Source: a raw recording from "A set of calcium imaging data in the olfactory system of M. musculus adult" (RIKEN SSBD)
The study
In vivo two-photon GCaMP imaging of the adult mouse olfactory system (sensory neuron cell bodies, their axon terminals in glomeruli, and mitral/tufted cell dendrites and cell bodies), made to compare activity during nasal airflow with activity during odors at several dilutions.

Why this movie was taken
It is one trial of many, not chosen for what it shows. A tracheotomized living mouse receives artificial sniffing (one cycle per 0.6 s, inferred) and anisol 1:100 (dilution inferred from the file name). Mitral/tufted cells express the calcium sensor GCaMP3; the imaged parts are inferred to be dendrites in glomeruli. Both panels show the same 509 x 509 µm field (1.99 µm per pixel). Left, gray: fluorescence. Right: dF/F against the mean of 48-53 s; black no change, red +30%, yellow +80%, white +150% or more, blue -25%, cyan -50%. The 88 frames are 0.429 s apart, covering 39.9-77.3 s of an 81 s recording. Stimulus times are not recorded; onset near 55 s is inferred from sampled trials of the series, and the end is unknown. Limits: 3-frame running mean, 4 µm blur on dF/F, detector offset not subtracted, no motion or bleaching correction. Single sniffs are not resolved; fast flicker or banding may be aliasing.

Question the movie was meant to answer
Does mitral/tufted cell calcium signal change around the inferred odor time, and if so where, when and in which direction?

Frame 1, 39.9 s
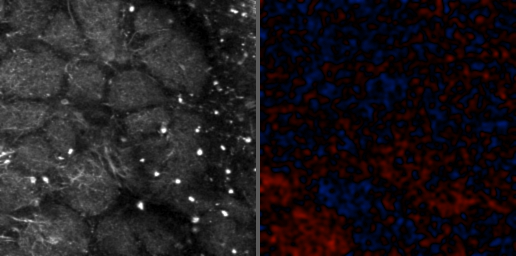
The tissue is the surface of a living mouse's olfactory bulb, where mitral and tufted cells receive smell input. Each rounded, faintly textured territory is probably one glomerulus, a neuropil ball packed with the GCaMP3-filled dendritic tufts of its own mitral/tufted cells; a few thicker dendrites stand out as bright strands, and the dim seams between are probably periglomerular cell bodies and other unlabelled tissue. The compact bright spots, densest where glomerular outlines fade, could be dendrites cut in cross-section or strongly labelled debris; the frame cannot settle which.

From other work, sensory axons sharing one odorant receptor converge on a glomerulus and release glutamate onto these tufts; calcium then enters through glutamate receptors and voltage-gated channels, while local interneurons can suppress the response. Anisol should therefore change only some glomeruli, upward or downward.

About 15 s before the inferred odor, the network is at rest under artificial sniffing. Most glomeruli differ from the later reference period only by noise. Two neighbouring glomeruli, including one with bright dendritic strands, sit modestly higher, and the strand-rich one adjoining them slightly lower. That glomerulus-shaped pattern suggests drifting spontaneous or airflow-driven activity, though slight tissue movement could contribute.

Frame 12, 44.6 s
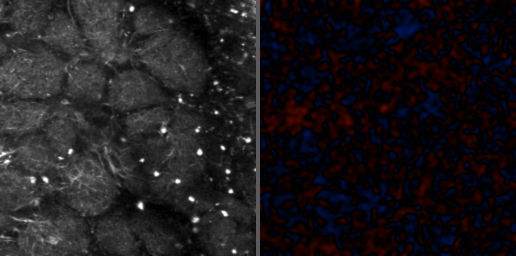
Mitral/tufted cells are still at rest, and their tufts show only small, brief calcium fluctuations that differ between glomeruli. Of the two glomeruli that began raised, the large lower one is back near reference within half a second, while its side neighbour stays 3-5% high until about 41.6 s. By 43.3-43.8 s both have dipped slightly below reference, and by 44.6 s they are close to it again. The strand-rich neighbour dips at 41.2, 42.9 and, most clearly, 44.2 s (about 5%), returning towards reference each time, so its calcium is probably following a rhythm rather than drifting. Late in the interval, a glomerulus further up the same side sits modestly high while a small one across the field sits modestly low.

Because neighbours change in opposite directions and at different times, bleaching or a field-wide change is unlikely; the dendrites also stay in place, which weakens tissue movement as an explanation. Probably each glomerulus follows its own balance of airflow-driven axonal input and local inhibition, with the sniff rhythm undersampled into slower waxing and waning. This is the variability any odor response must exceed.

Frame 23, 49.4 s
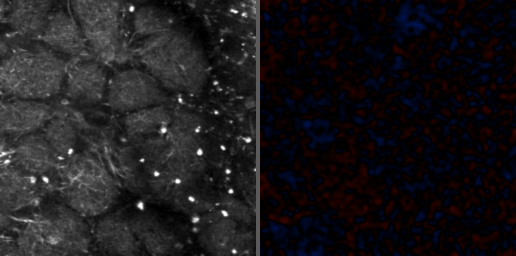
Mitral and tufted cells remain at rest before the inferred odor, with individual glomeruli still drifting weakly around their own calcium level. The elevated glomerulus from 44.6 s settles within about a second, while a small glomerulus just below it dips most clearly at 45.5 s and then stays near or faintly below reference. A large glomerulus above them falls modestly around 46.8-47.6 s and is back by 48.5 s. Its dip stops sharply at its border with the adjoining glomerulus, as expected if tufts sharing one axonal input rise and fall together.

The dendrites hold their positions, so movement is a poor explanation. Less axonal drive or more local inhibition could each lower calcium this way; the movie cannot separate them, and sniff aliasing remains possible. The flatter map at 48.5-49.4 s need not mean a quieter network, because these frames belong to the reference period itself. Nothing yet resembles an odor response.

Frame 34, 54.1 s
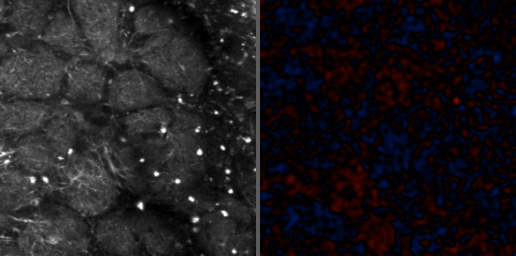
Mitral and tufted cells are still at rest, and the strand-rich glomerulus keeps alternating as it has since the start of the movie. Its calcium sits faintly high at 49.4 s, dips at 50.2 s, rises at 51.1 s and dips again at 51.9 s. It is near reference at 52.4 s, partly low at 53.2 s and modestly high at 54.1 s, swinging by about 3-4% either way. Returning about every 1.5 s, this is the period a 0.6 s sniff should take when sampled by 0.429 s frames, so these tufts are probably following airflow-driven axonal input; the three-frame averaging would shrink the true swing about fivefold. In other mice, artificial sniffing of clean air activates about half of glomeruli in their sensory axons and about 80% in mitral cell dendrites [PMC13116878].

A small glomerulus above it rises as a sharply bounded unit at 51.9-52.8 s while adjoining neuropil dips, and both changes have largely faded by 53.2 s. The dendrites stay in place, so local differences in sniff timing or inhibition are likelier than movement. By 54.1 s, just before the inferred onset, no glomerulus has departed from this baseline.

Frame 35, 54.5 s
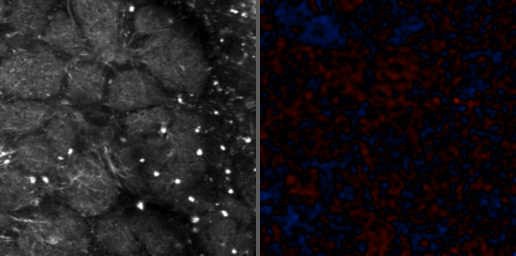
Mitral and tufted cells have not clearly responded to odor yet: their tufts still show only weak baseline shifts, now in a different set of glomeruli. A small glomerulus near the upper edge of the field dips as a unit, and part of another across from it dips more faintly. Just below, a large glomerulus that was partly low at 54.1 s moves to or slightly above reference, and its two neighbours stay faintly high. The strand-rich glomerulus loses its modest rise, in keeping with the alternation described earlier.

The dip follows a glomerular outline, so those tufts probably received less airflow-driven input or more local inhibition. The weak rise instead spans several glomeruli in a broad band, which could arise because each frame is scanned line by line across the sniff cycle. Neither change exceeds earlier fluctuations, so an odor response would have to persist or grow in the same glomeruli.

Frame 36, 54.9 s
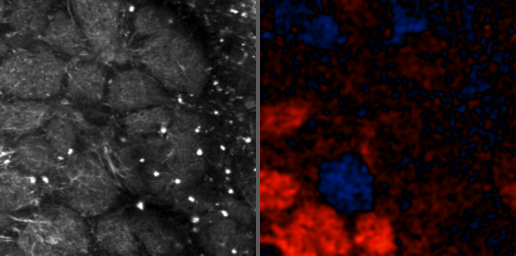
Mitral and tufted cells have now begun what is very probably the odor response, with several glomeruli excited. Within one frame interval, calcium rises to about 20-25% above reference in two neighbouring glomeruli at the lower edge and one at the adjacent side, and to about 15% in another further up that side. Their raw fluorescence brightens too, without dendrites shifting. These tufts are probably receiving glutamate from axons whose receptors bind anisol.

The strand-rich glomerulus instead falls almost throughout its outline, by about 6%. Its sniff-linked alternation was due to turn low at this moment, but this dip is somewhat deeper than any before it, so only part of it can be credited to odor. Its tufts must have had some resting calcium to lose, perhaps maintained by airflow. Reduced axonal input or inhibition driven by the excited neighbours could add to the fall. Frame averaging hides whether excitation came first.

The dip near the upper edge persists and another across from it strengthens, but both began earlier, so their link to odor remains uncertain. Most other glomeruli barely change.

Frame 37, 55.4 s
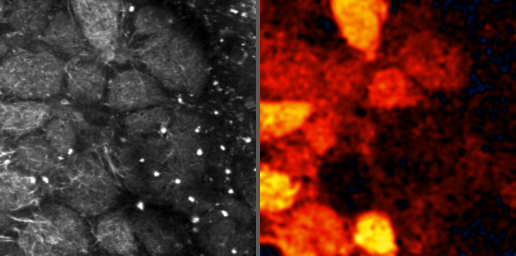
Mitral and tufted cells now respond strongly and widely. Calcium in three of the glomeruli excited first climbs to roughly 60-75% above reference, while the large lower one, initially among the strongest, reaches only about 40%. Its axons may bind anisol less well, or its tufts may be more strongly inhibited.

A glomerulus at the upper edge jumps from near reference to about 55%, sharply within its own outline. Its lag may be real, but line-by-line scanning could also make lower glomeruli appear earlier if odor arrived mid-frame. Many others rise by about 15-35%, several with distinct borders, suggesting weaker input at this concentration; scattered fluorescence may add to the haze between them.

The strand-rich glomerulus returns to near reference, so its dip lasted no longer than one turn of its sniff-linked alternation; any odor suppression there is either brief or offset by new excitation. The two upper dips also disappear, making sustained odor inhibition there unlikely. The dendrites stay in place, and tissue beyond the glomeruli barely changes.

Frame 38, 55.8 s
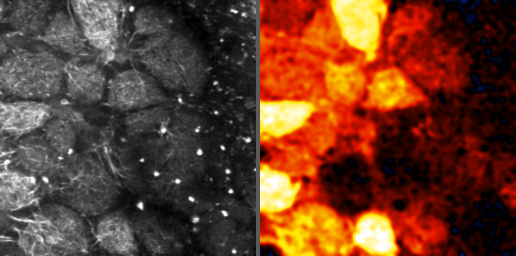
Mitral and tufted cell excitation is still growing and recruiting more glomeruli. The four strongest now stand roughly 100-130% above reference, and their dendritic tufts visibly brighten in the raw fluorescence. Their rise over successive frames could be an abrupt calcium rise smeared by the three-frame averaging and GCaMP3's own kinetics, so the true onset may be faster.

Two adjoining mid-field glomeruli climb to about 65%. One had barely stood out from its surroundings and now fills a sharp outline. The small glomerulus beside the strong one at the upper edge, still near reference a frame ago, jumps to about 50%. These tufts probably receive weaker or later axonal input, or recruit slowly through local excitation. The large lower glomerulus rises from about 40% to 65%, so its earlier lag reflected slow growth as well as weak drive.

The strand-rich glomerulus stays near reference beside strongly excited neighbours. That argues against a field-wide artefact or scattered light causing most of the rise; its tufts probably lack anisol-sensitive input, or inhibition cancels it.

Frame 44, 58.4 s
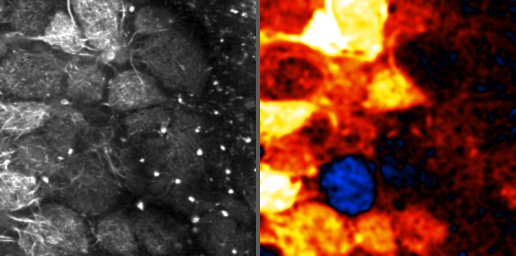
Mitral and tufted cell output is now being sorted: excitation persists in some glomeruli, fades in others, and one becomes clearly suppressed. The strand-rich glomerulus slips below reference from 56.7-57.1 s and lies about 13% below by 57.9-58.4 s, well beyond its baseline swings and sustained over several frames.

By 56.7 s the large glomerulus in the upper part of the field and a small, weakly excited one near the side lose most of their rise, and the large glomerulus at the side falls from about 47% to 17% by 58.4 s. This similar timing suggests delayed interglomerular inhibition, although falling axonal input would look similar. In other mice, suppressed mitral/tufted calcium was nearly always matched by less glutamate release onto the same tufts, which favours reduced input [PMC8059884]. A mid-field glomerulus and the smaller strong one at the lower edge peak around 56.2-56.7 s, then drop to roughly 45-50%, while the mid-field one's immediate neighbour stays near 77%.

A small glomerulus near the upper edge, late to respond, reaches the 150% display limit by about 57 s and stays there. Processes leaving it brighten too, probably dendrites carrying calcium beyond the tuft.

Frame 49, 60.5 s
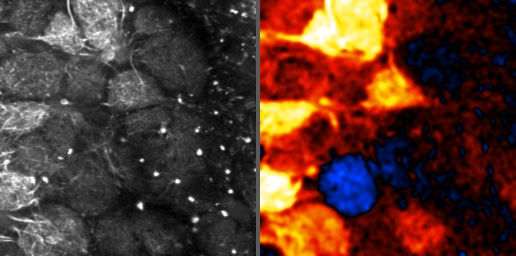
Mitral and tufted cell responses keep separating into sustained and transient ones. The four strongest glomeruli stay roughly 100-130% above reference, with only a slight decline. GCaMP3 would fade within a couple of seconds if firing stopped, so their axonal drive is probably continuing, and nothing yet marks odor offset.

The smaller lower-edge glomerulus falls from about 50% to 20% by 59.7 s and to below 10% by 60.5 s, while its weaker neighbour holds near 28%. The transient mid-field glomerulus also drops to about 18%, beside a neighbour still near 67%. Such unequal decay argues against bleaching alone and suggests glomerulus-specific adaptation of axonal input or local inhibition.

The strand-rich glomerulus stays suppressed, slightly deeper at about 17% below. A fainter dip spreads through adjoining neuropil, and the large upper glomerulus slips just below reference; both could reflect widening inhibition, but they remain close to baseline fluctuations.

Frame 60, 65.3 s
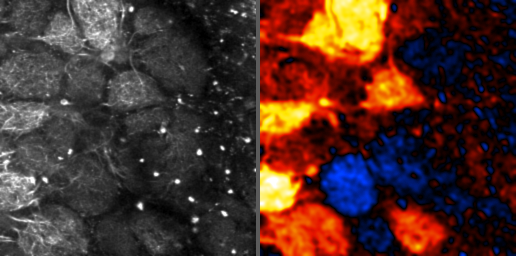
Mitral and tufted cells keep responding, but the balance shifts: excitation slowly weakens in most active glomeruli while suppression spreads. The small glomerulus at the upper edge slips from about 130% to nearly 80% above reference, and the large lower one from about 50% to 40%. This gradual decline probably reflects adaptation of axonal input or accumulating inhibition, with bleaching a possible contributor; an abrupt odor offset should produce a faster collapse.

At the lower edge, two neighbours diverge. The transient glomerulus crosses just below reference by about 62 s and stays there, near 5% low, while the one beside it climbs from about 27% to 36%, its tufts brightening in raw fluorescence. The riser may be gaining axonal drive or escaping inhibition, and bleaching cannot explain it.

The strand-rich glomerulus remains 15-20% below. The dip in adjoining neuropil deepens to about 7% and persists, which strengthens the case for real suppression there; the large upper glomerulus stays only weakly low and fluctuates.

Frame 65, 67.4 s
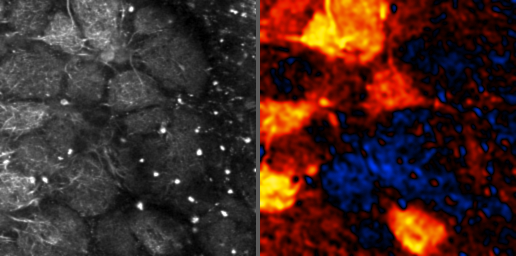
Mitral and tufted cells have probably just lost their odor input. After a slow decline to 66.6 s, excitation and suppression both begin collapsing by 67.0 s and much further by 67.4 s. The large lower glomerulus falls from about 30% to 10% above reference and its tufts dim, while the strong upper-edge glomerulus and the two strong side ones drop to roughly 55-75%. The strand-rich glomerulus recovers from nearly 20% to about 7% below. This abrupt, shared timing is what the slow decline lacked, so odor offset near 67 s is likely, though unrecorded. The small upper-edge glomerulus alone among the strongest does not fall, staying near 75%. Such unequal decay could reflect lingering odor or axonal drive in some glomeruli.

The lower-edge riser instead jumps from about 36% to 55%, brightening in raw fluorescence, and a glomerulus cut by the field's lower corner, flat until now, starts to rise. Their tufts are probably released from inhibition, or rebounding from it, while some drive remains; a true off-response in their axons is also possible. The neuropil beside the strand-rich glomerulus stays low, so its suppression either outlasts the odor or has another source.

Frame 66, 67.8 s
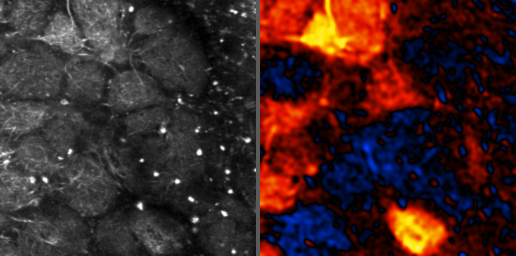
The mitral and tufted cells' odor response keeps collapsing, which supports odor offset near 67 s. One of the strongest glomeruli at the side falls from about 75% to 35% above reference within a frame, and its tufts dim in raw fluorescence. The upper-edge glomerulus and another strong one further up the side drop to about 30-40%. The small upper-edge glomerulus stays near 75%, with its emerging process still raised. Response size alone therefore cannot explain the unequal decay; axonal drive or firing probably lingers there.

The large lower glomerulus swings from about 10% above to 10% below reference, and a large glomerulus at the side, distinct from the large upper one that stays near reference, dips more weakly. Such a fast undershoot is too abrupt for bleaching and probably reflects post-odor inhibition, spike-driven afterhyperpolarization or weakened airflow input. Meanwhile the transient lower-edge glomerulus returns to about reference, its neighbouring riser climbs to about 65%, the corner glomerulus passes 30%, and the strand-rich glomerulus recovers to about 4% below. The neuropil beside it stays weakly suppressed.

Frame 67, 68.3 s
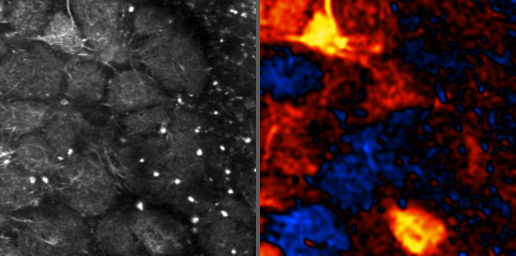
Mitral and tufted cells are leaving the odor state in two groups: most lose calcium quickly, while two large-response glomeruli hold theirs. The strong upper-edge glomerulus falls from about 40% to 20% above reference, and the two at the side drop to roughly 15-20%. As the upper-edge territory fades, processes extending sideways from the small glomerulus beside it stand out, still raised by about 50% while its tuft sits above 80%. This supports dendrites carrying that tuft's calcium rather than scattered light. The lower-edge riser also holds near 63%, so its rise outlasts the offset and is not a brief rebound.

The large lower and large side glomeruli sink slightly further, to about 11% and 8% below reference. This shared undershoot, glomerular in outline, probably reflects post-odor inhibition or reduced airflow-driven input. The strand-rich glomerulus dips again to about 7% below, a step close to its pre-odor sniff-linked swings, so it need not mean that recovery has stopped. The neuropil beside it is now only faintly low.

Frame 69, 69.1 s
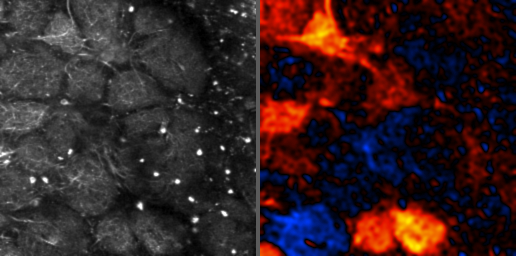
Mitral and tufted cells are not simply falling silent after the odor: two glomeruli become active again. The transient lower-edge glomerulus, weakly suppressed late in the odor, climbs from about 7% to 37% above reference, and its tufts brighten up to the border with the riser. Its climb over several frames suggests release from inhibition or a true off-response. A side glomerulus that had fallen with the others turns upward, from just under 20% at 68.3 s to about 35% at 69.1 s, while the tissue just below it keeps fading. This could be a burst of renewed airflow or residual-odor input, but two frames cannot rule out sniff aliasing.

The small upper-edge glomerulus now fades from above 80% to 55%, together with its processes. Having held steady through the first second of the collapse, its tufts probably lost their drive late rather than clearing calcium slowly. The riser slips only slightly.

The large side glomerulus returns to reference, making its undershoot brief, whereas the large lower one stays about 12% below. The strand-rich glomerulus is within about 3% of reference, so its odor-time suppression has almost lifted.

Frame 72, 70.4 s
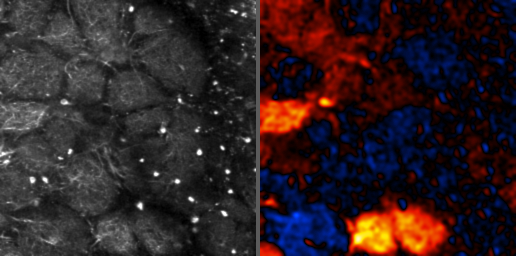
The bulb is now in a late, glomerulus-specific phase rather than a uniform return to rest. The transient lower-edge glomerulus climbs steadily from about 37% to 65% above reference and overtakes its neighbouring riser, which slips to about 45%. The side glomerulus rises further, to about 45%, and its dendritic strands brighten. Because this rise lasts several frames, sniff aliasing is now a poor explanation; release from inhibition or late axonal input is likelier.

A compact spot just beyond the side glomerulus climbs in step, from about 30% to 58%, as it also did during the odor, so it is living and active rather than debris. At about 14 µm across, with a taper at one end, it is probably a tufted or periglomerular cell body, or a dendrite leaving that glomerulus.

The small upper-edge tuft meanwhile falls to below 20%, its process fading slightly more slowly. The large lower glomerulus stays about 10% below reference, so its tufts remain suppressed while its lower-edge neighbours are excited. The strand-rich glomerulus is near reference, fluctuating within or slightly beyond its baseline range, and the large upper one is only about 4% low.

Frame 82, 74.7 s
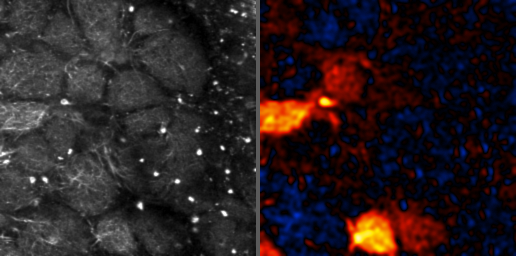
Most mitral and tufted cells are now settling back towards rest, while a few glomeruli sustain late activity some 7 s after the probable odor offset. The transient lower-edge glomerulus edges up to roughly 80% above reference by about 72 s, then eases to about 65%. Its neighbouring riser fades steadily from about 45% to 13%, its tufts dimming in raw fluorescence. GCaMP3 decay alone should not hold a signal this long, so the first glomerulus is probably still firing, through lingering axonal input or slow local excitation that its neighbour lacks or is losing.

The side glomerulus peaks near 60%, then declines slightly. The compact spot beside it climbs to about 85% and stays bright, and a short strand nearby brightens too, consistent with a cell body and dendrite linked to that glomerulus. The mid-field glomerulus that responded transiently also creeps up, from about 11% to 17%, a weaker late activity within its outline.

Elsewhere, the upper-edge territory loses its remaining excitation, its small glomerulus ending just below reference. The strand-rich glomerulus is at reference, and the large lower one rises from about 10% to 4% below. Its post-odor suppression is therefore lifting, probably as inhibition wanes or airflow-driven input returns.

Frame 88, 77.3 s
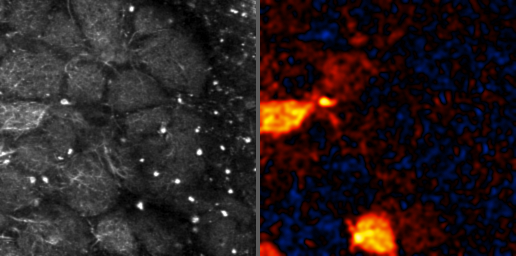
Most mitral and tufted cells are back near rest about 10 s after the probable odor offset, but a few glomeruli have still not switched off. The transient lower-edge glomerulus eases only slightly, to roughly 60% above reference, while its neighbouring riser continues down to about 7%. The side glomerulus stays mostly near 50-60%, softening to about 40% around 76.4 s and returning by 77.3 s, and its compact spot and the short strand nearby remain raised with it. The corner glomerulus holds near 28% and the transient mid-field one near 11%. Calcium this persistent is probably maintained by continuing firing, through lingering axonal input or local excitation; the movie cannot separate these.

The weak suppression in the large lower glomerulus fades to about 3%, suggesting that inhibition is waning or airflow-driven input is returning, while a faint dip of about 5% remains at the small upper-edge glomerulus that had responded most strongly. The strand-rich glomerulus is faintly high at 76.4-76.9 s and faintly low by 77.3 s, a swing only slightly larger than those before odor, so its airflow-linked rhythm has probably returned. The imaged period therefore ends with most of the network in its baseline regime, but recovery incomplete.

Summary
Each glomerulus is a unit in which mitral/tufted cell dendrites receive olfactory sensory axons. Axonal glutamate raises dendritic calcium, while local interneurons can restrain it. From 39.9 to 54.5 s, tufts showed only weak, glomerulus-specific fluctuations. The strand-rich glomerulus alternated every 1.5 s, as the 0.6 s sniff should appear at this frame rate, so airflow probably drove it. Calcium rose abruptly in several glomeruli at 54.9 s and spread and strengthened until about 57 s, when the strongest reached the 150% display limit.

Responses then diverged. Some glomeruli stayed excited with slow decline, others fell back within seconds, and the strand-rich glomerulus was held about 15-20% below reference. This probably reflects different axonal input shaped by adaptation and inhibition. A collapse beginning near 67.0 s suggests odor offset. The strand-rich glomerulus then recovered almost fully within about 2 s, two large glomeruli undershot by about 10%, and a few rose late. By 77.3 s most cells were near rest, but a lower-edge and a side glomerulus remained about 60% high, and a third, cut by the field's lower corner, was about 28% high.

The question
Yes: mitral/tufted calcium changes around the inferred odor time, in both directions. Excitation begins at 54.9 s, one frame after the ordinary baseline of 54.5 s, and fills distinct glomeruli by 55.4-55.8 s. The strand-rich glomerulus dips about 6% at 54.9 s, when its sniff-linked alternation was due to turn low, is near reference at 55.4-55.8 s, then falls from about 57 s and is clearly suppressed at 60.5 s. The frames from 67.0 to 68.3 s show the shared collapse, and those from 69.1 to 77.3 s the late activity.

The movie answers where and in which direction clearly, but timing only partly: stimulus times are unrecorded and averaging blurs onset. A second anisol trial of the same field repeats the onset, suppression, collapse and late rises at nearly the same times, so these are locked to the stimulus schedule. Without an airflow-only comparison, neither trial proves that odor itself caused every change.

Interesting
1. The lower-edge glomerulus excited briefly, then weakly suppressed, climbs to about 80% after the probable offset; the corner one also goes from near reference to about 40% by 68.3 s. This could be release from inhibition or an axonal off-response. The rise is certain and recurs in the second trial; its cause is not known. Image axons and tufts together, with recorded odor timing and local GABA receptor block.

2. The side glomerulus responds, fades to about 20% by 68.3 s, then recovers to about 60% with its compact spot and a short strand nearby. Lingering odor or local re-excitation could explain this. The second rise is repeated in the other trial, which makes a chance burst unlikely. Measure odor clearance and vary airflow.

3. The strand-rich glomerulus loses 15-20% of its signal beside excited neighbours, implying calcium maintained at rest, probably by airflow. Suppression is convincing and repeatable; its source is unknown. In other mice, suppressed mitral/tufted calcium was nearly always matched by reduced glutamate input [PMC8059884], so less axonal drive is as plausible as lateral inhibition. Stop airflow, compare axonal calcium, and silence periglomerular or short-axon cells.

